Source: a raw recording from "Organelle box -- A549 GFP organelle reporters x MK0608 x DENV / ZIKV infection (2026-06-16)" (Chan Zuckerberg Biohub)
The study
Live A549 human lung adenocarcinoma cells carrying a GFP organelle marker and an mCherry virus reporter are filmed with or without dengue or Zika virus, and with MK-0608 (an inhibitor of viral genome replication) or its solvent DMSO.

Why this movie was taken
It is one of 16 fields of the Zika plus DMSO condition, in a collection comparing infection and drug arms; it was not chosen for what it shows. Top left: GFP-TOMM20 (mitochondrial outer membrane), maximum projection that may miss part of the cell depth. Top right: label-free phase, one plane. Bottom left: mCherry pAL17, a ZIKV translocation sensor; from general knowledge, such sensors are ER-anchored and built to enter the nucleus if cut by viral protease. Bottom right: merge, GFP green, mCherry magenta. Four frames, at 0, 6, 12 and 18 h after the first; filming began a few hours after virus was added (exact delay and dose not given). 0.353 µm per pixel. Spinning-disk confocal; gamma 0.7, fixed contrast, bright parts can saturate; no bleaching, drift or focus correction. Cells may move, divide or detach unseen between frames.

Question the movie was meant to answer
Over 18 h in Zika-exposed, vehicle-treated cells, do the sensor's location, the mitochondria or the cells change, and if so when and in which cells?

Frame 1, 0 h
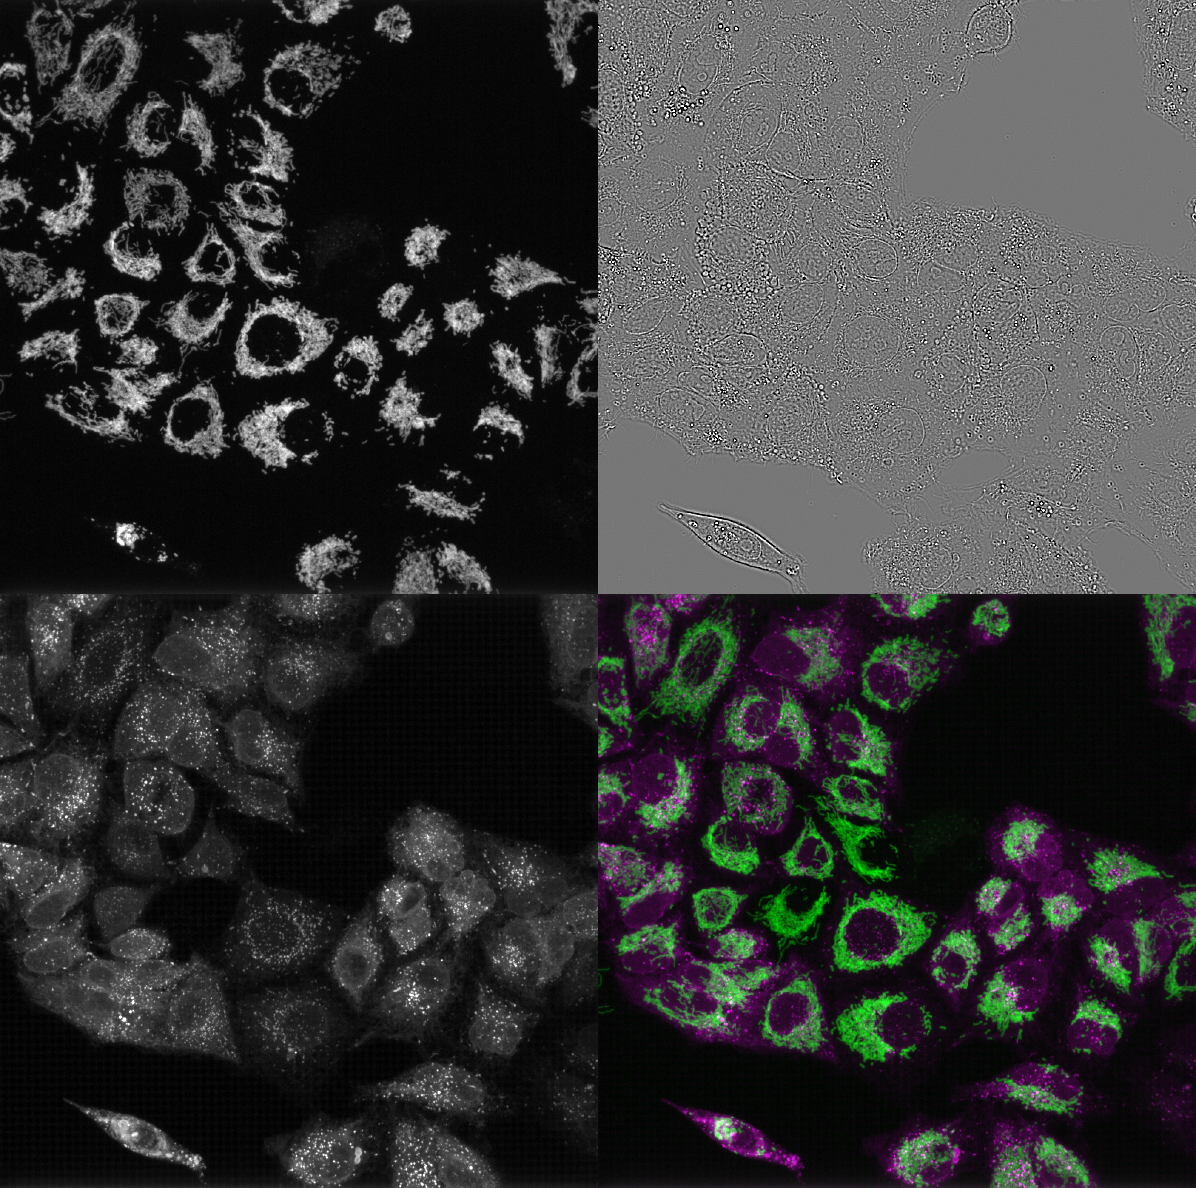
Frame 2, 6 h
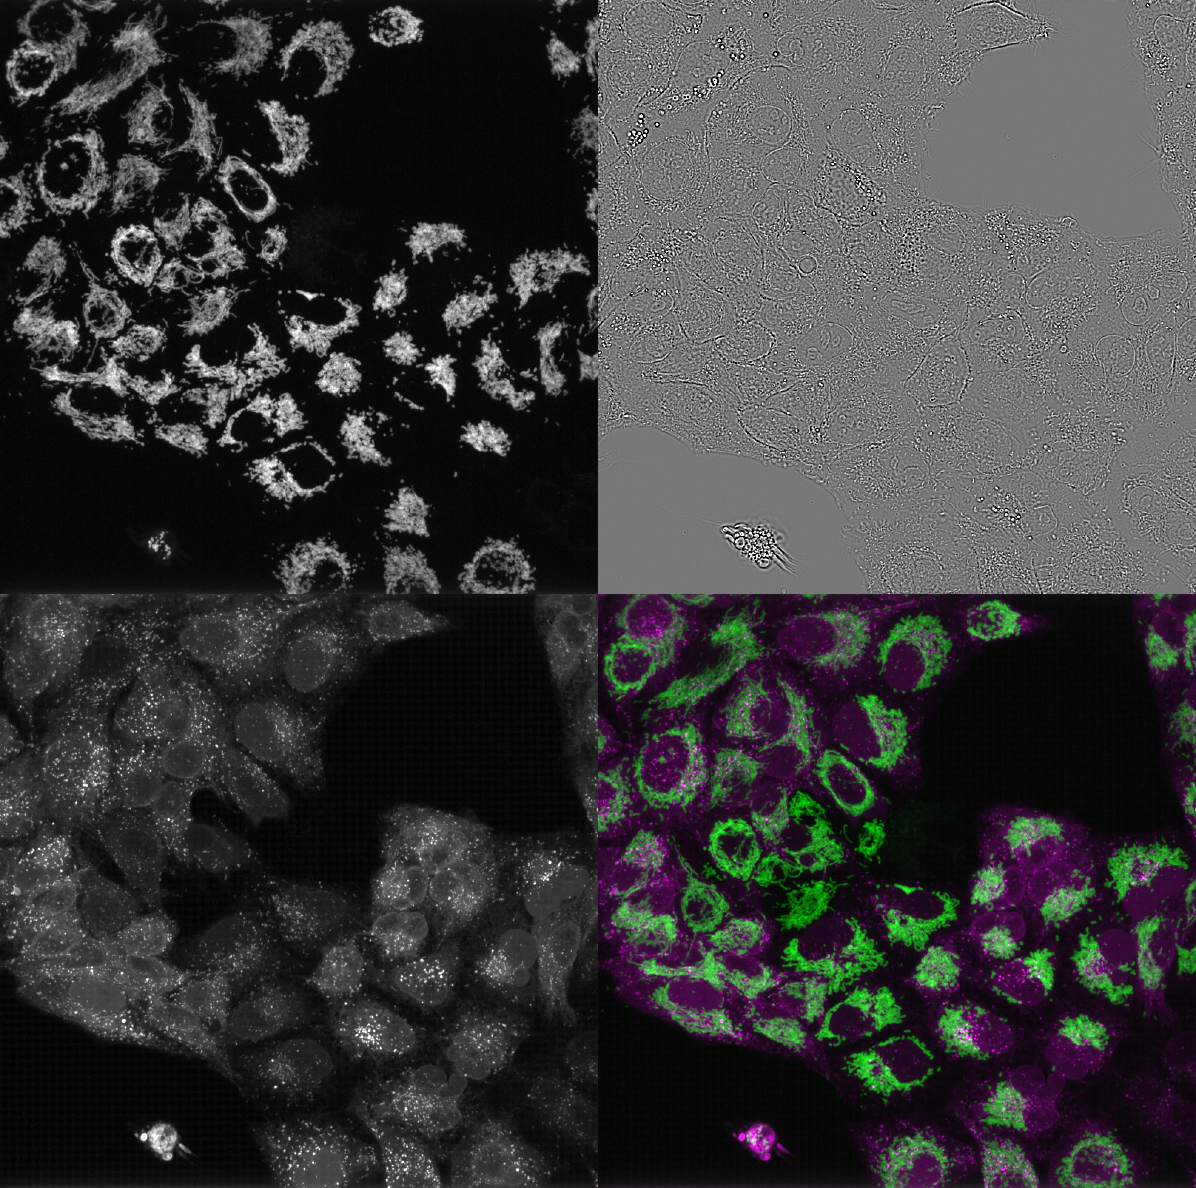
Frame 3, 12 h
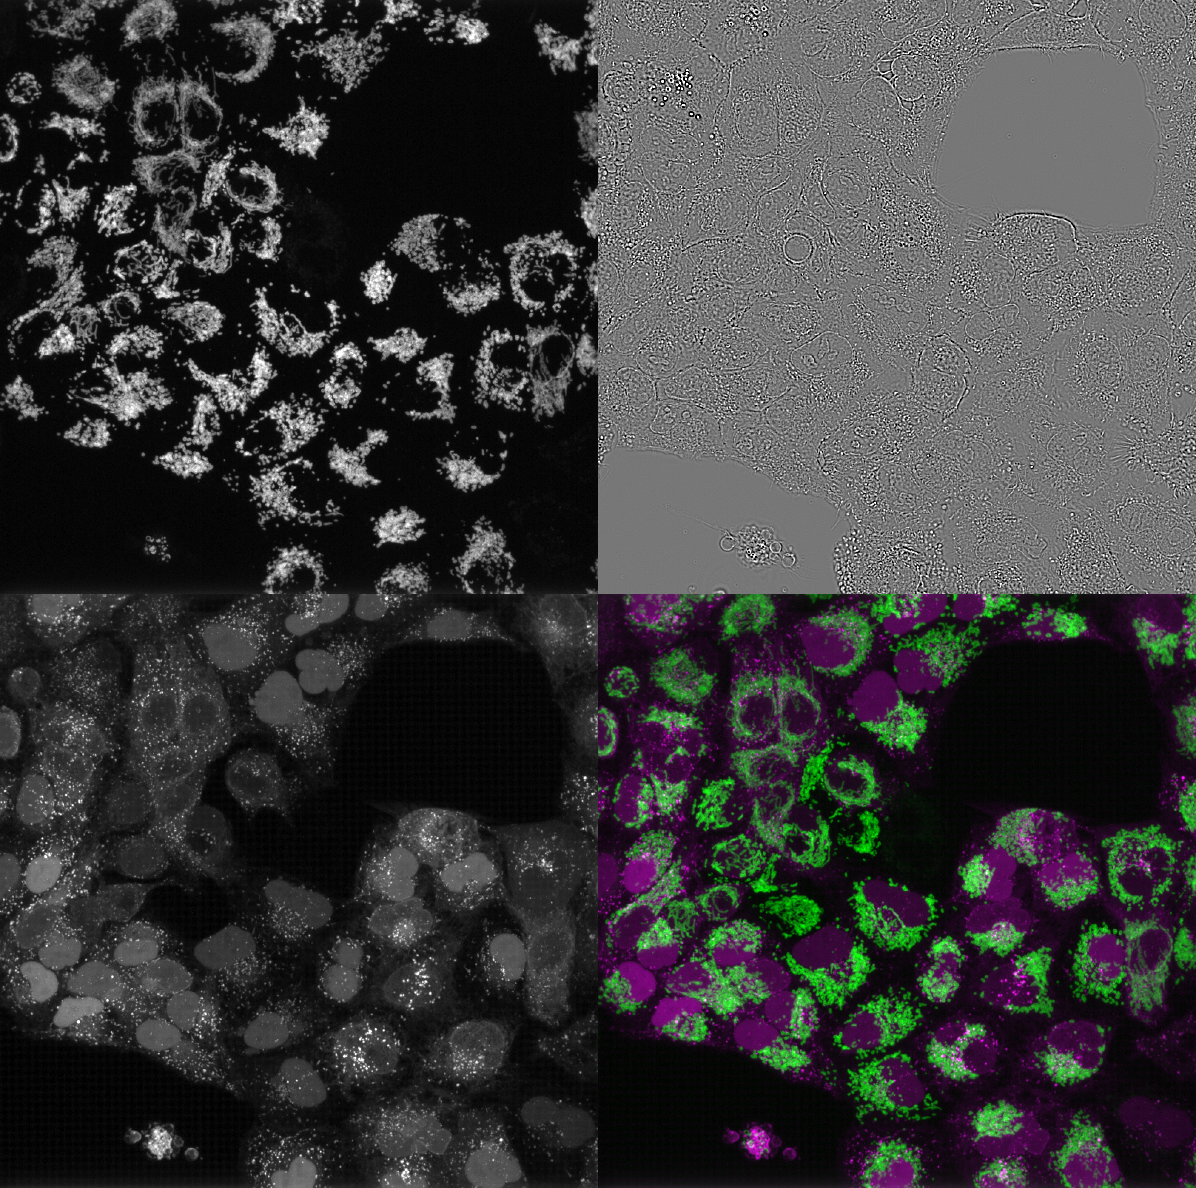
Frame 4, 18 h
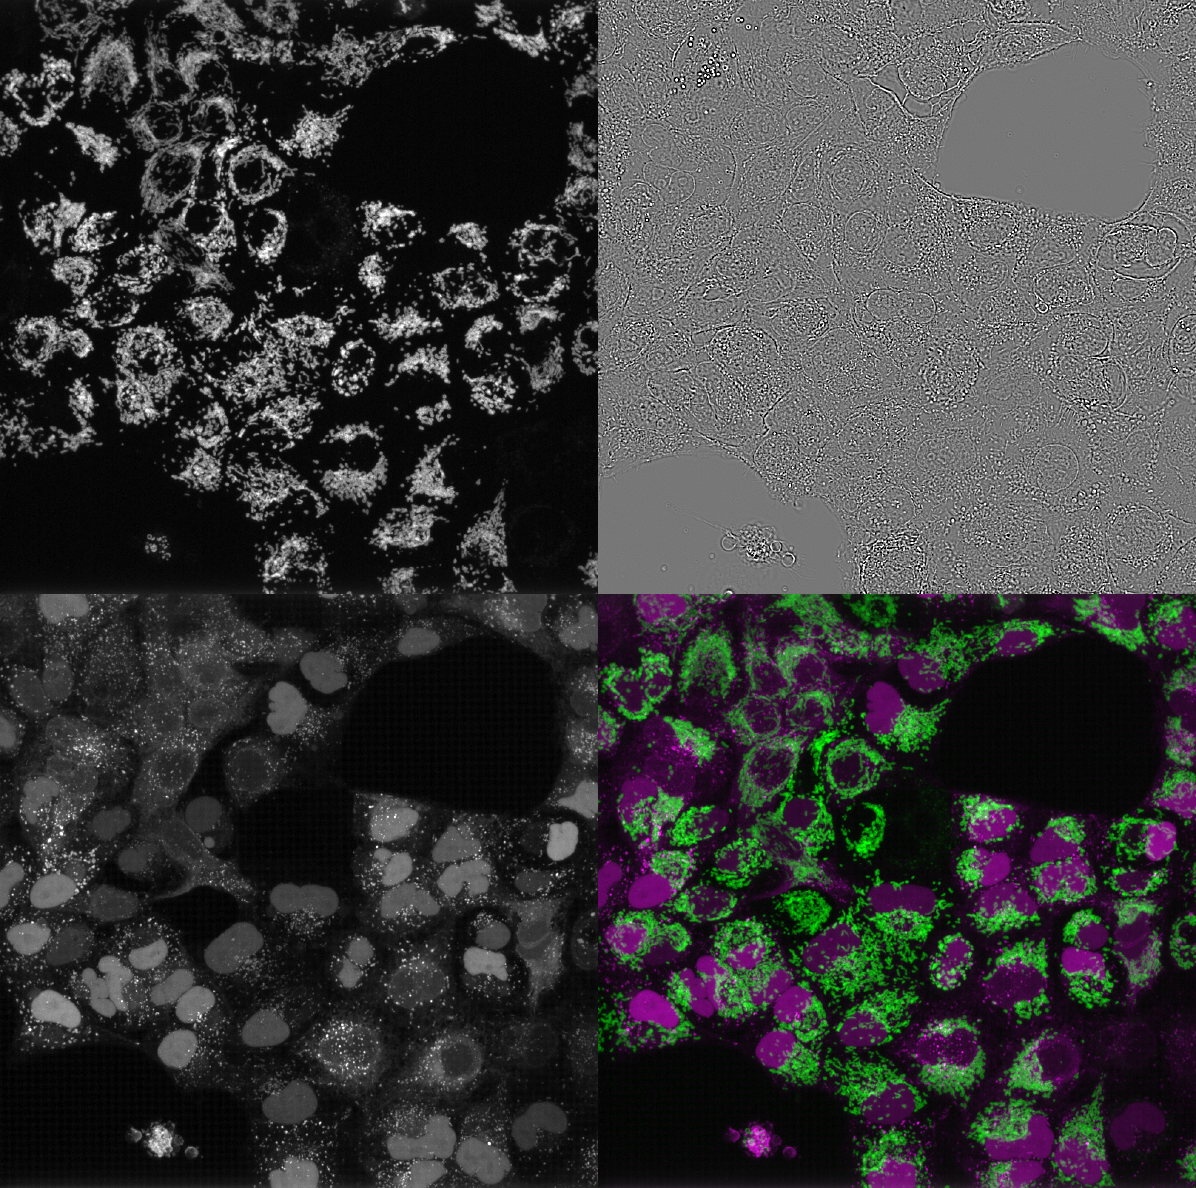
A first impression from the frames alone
A contiguous patch of cells keeps dark nuclei and threaded mitochondria inside an otherwise responding sheet. Frames: at 12 and 18 h a group of neighbouring cells still has nuclei darker than the cytoplasm and long fine TOMM20 threads, while cells next to it have mCherry-filled nuclei and short rods or dots. The two readouts agree and the cells share the same illumination, which argues against a purely optical cause. Inference: the patch could be interferon-protected, a clone with poor virus entry or replication, or late infected. The grouping matters because random infection at a uniform dose would scatter negative cells. Weak or poorly cleaved sensor alone would not explain the threaded mitochondria.

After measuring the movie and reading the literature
Cells that escape the Zika sensor sit together
In one lung-cell sheet exposed to Zika virus, six neighbouring nuclei still show no infection signal at 18 hours and their cells keep thread-like mitochondria, but the cells they seem to come from already looked unusual at the start, so they may be a family that the virus missed or reached late; the cause is untested.

Three tests that would settle the cause could not be run: lineage between 6 h frames, viral antigen or RNA, and interferon response. Only one infected vehicle well exists for this marker.

What is seen is firm. By 18 h most cells in this Zika-exposed field have moved the sensor into the nucleus. Six neighbouring nuclei in the upper left have not: 6 of 6 have nuclear to cytoplasmic mCherry below 1, and the ratio was below 1 in the earlier frames. Their mitochondria are long threads (6 of 6 above the responders' upper quartile), beside short rods in the same exposure. Sensor level is average.

Non-responders are grouped in this field: 16 of 65 nuclei, 47 neighbour pairs against 18.9 by shuffling, and 19 against 7.8 without the patch. My first ratio mislabelled some large filled nuclei, so these corrected values replace checks. Grouping then repeats clearly in one of three other fields of the well; one is not significant and one rests on labels that disagree with the eye. Contiguity alone is modest: the largest touching group is 4 against 2.2 expected, p=0.04. Seeds were not blind.

The interpretation changes. At 0 h all three apparent founders already had thin, long and fairly dim TOMM20 networks; 1 of 35 other cells was as thin and dim, and it lay beside them. So the threads are not an independent second sign that virus is absent. The other non-responders here share fewer broken ends but not long threads (p=0.63) or dim GFP (p=0.67), and no other field shows a patch with this look.

Nuclei in the patch rise from three to six by eye, and TOMM20 level is alike among neighbours in all four fields. The simplest account is a family that was unhit, hit late or less susceptible, staying adjacent after division; this is inference. Uneven virus arrival is a close rival and interferon is not excluded. Maximum projection could affect thread length but hardly dark nuclei.

Whole-field mitochondrial breakage does rise in the four infected vehicle fields (ends per skeleton pixel 0.139-0.154 at 18 h) and stays near 0.12 in one uninfected and one MK-0608 field.

The record reports none of this. The nearest paper opened, PMC5850402, has a Zika protease sensor in A549 with surviving signal-negative cells; grouping of those cells and their prior mitochondrial look are what is left as new. Zika-induced fragmentation (PMC7785723; PMC7381349) and shared sister fates under a drug (PMC6299096) are in print. Frequent imaging, NS3 or dsRNA staining and JAK inhibition in several wells would decide.

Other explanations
1. Uneven virus arrival or spread, with later infection expected: 22%. For: grouping extends beyond the patch and intermediate nuclei exist. Against: no gradient was seen; none was measured. Later frames would decide.
2. Interferon or other neighbour protection: 14%. For: A549 makes interferon-beta after Zika (PMC7349056). Against: strong responders sit close by and the cells' look precedes the response. No readout; not excluded.
3. Chance plus choosing the most striking patch: 8%. A touching group of 4 (50 px rule) arises in about 4% of shuffles.
4. Weak or uncleavable sensor: 3%. Sensor level is average in the patch; cleavability was not tested.
5. Imaging or measurement artefact: 3%. Depth missed by the GFP maximum projection could alter apparent thread length, but not plausibly create dark nuclei in focus beside filled ones in the same exposure. The mCherry projection method is not stated. Hand seeding was not blind and lobed nuclei can count twice, which inflates neighbour statistics.

The first reader's use of threads as independent corroboration is weakened, because the threads were there at 0 h.

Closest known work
Nearest: PMC5850402 (opened): Zika ER-tethered NLS-GFP sensor in A549; nuclear entry from 8-9.5 h, and cells without nuclear signal in infected cultures mostly survive. Same kind of sensor and cell line. Left as new: the spatial grouping of non-responders and their mitochondrial look before the response; the passages read test neither.
PMC7785723 (opened): Zika fragments mitochondria in neural stem and SNB-19 cells in proportion to viral protein; fixed cells, no grouping; notes elongation in Huh7 by Chatel-Chaix 2016.
PMC7381349 (opened): TOM20 fragmentation in Zika-infected retinal cells at 48 h; fixed, no grouping.
PMC6299096 (opened): sisters share fate about 80% of the time under cisplatin, not through proximity; no virus.
PMC10374626 (opened): neighbourhood and cell state in HSV-1 infection; different virus, fixed.
PMC7349056 (opened): RIG-I-dependent interferon in Zika-infected A549; bulk.
PMC9640912 (abstract only): dengue protease reporter. PMC9682998 (abstract only): interferon protects bystander A549 from influenza after RSV.

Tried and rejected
Own first N/C ratio: rejected as flawed for large nuclei and replaced; it had overstated C_5_15 (p=0.004 became 0.095). Patch alone drives the grouping: rejected (19 vs 7.8 pairs without it). Local density, edge or GFP strata: no change, under the earlier ratio only. TOMM20-GFP as a general predictor: inconsistent (rho 0.08 in main, -0.22 to -0.31 elsewhere). GFP brightness driving the ends score at 0 h: no relation (rho -0.10). Long threads as a general mark of non-responders: not supported. Literature searches gave no direct precedent. Not done: blind seeding, lineage tracking, clustering in controls, other wells.

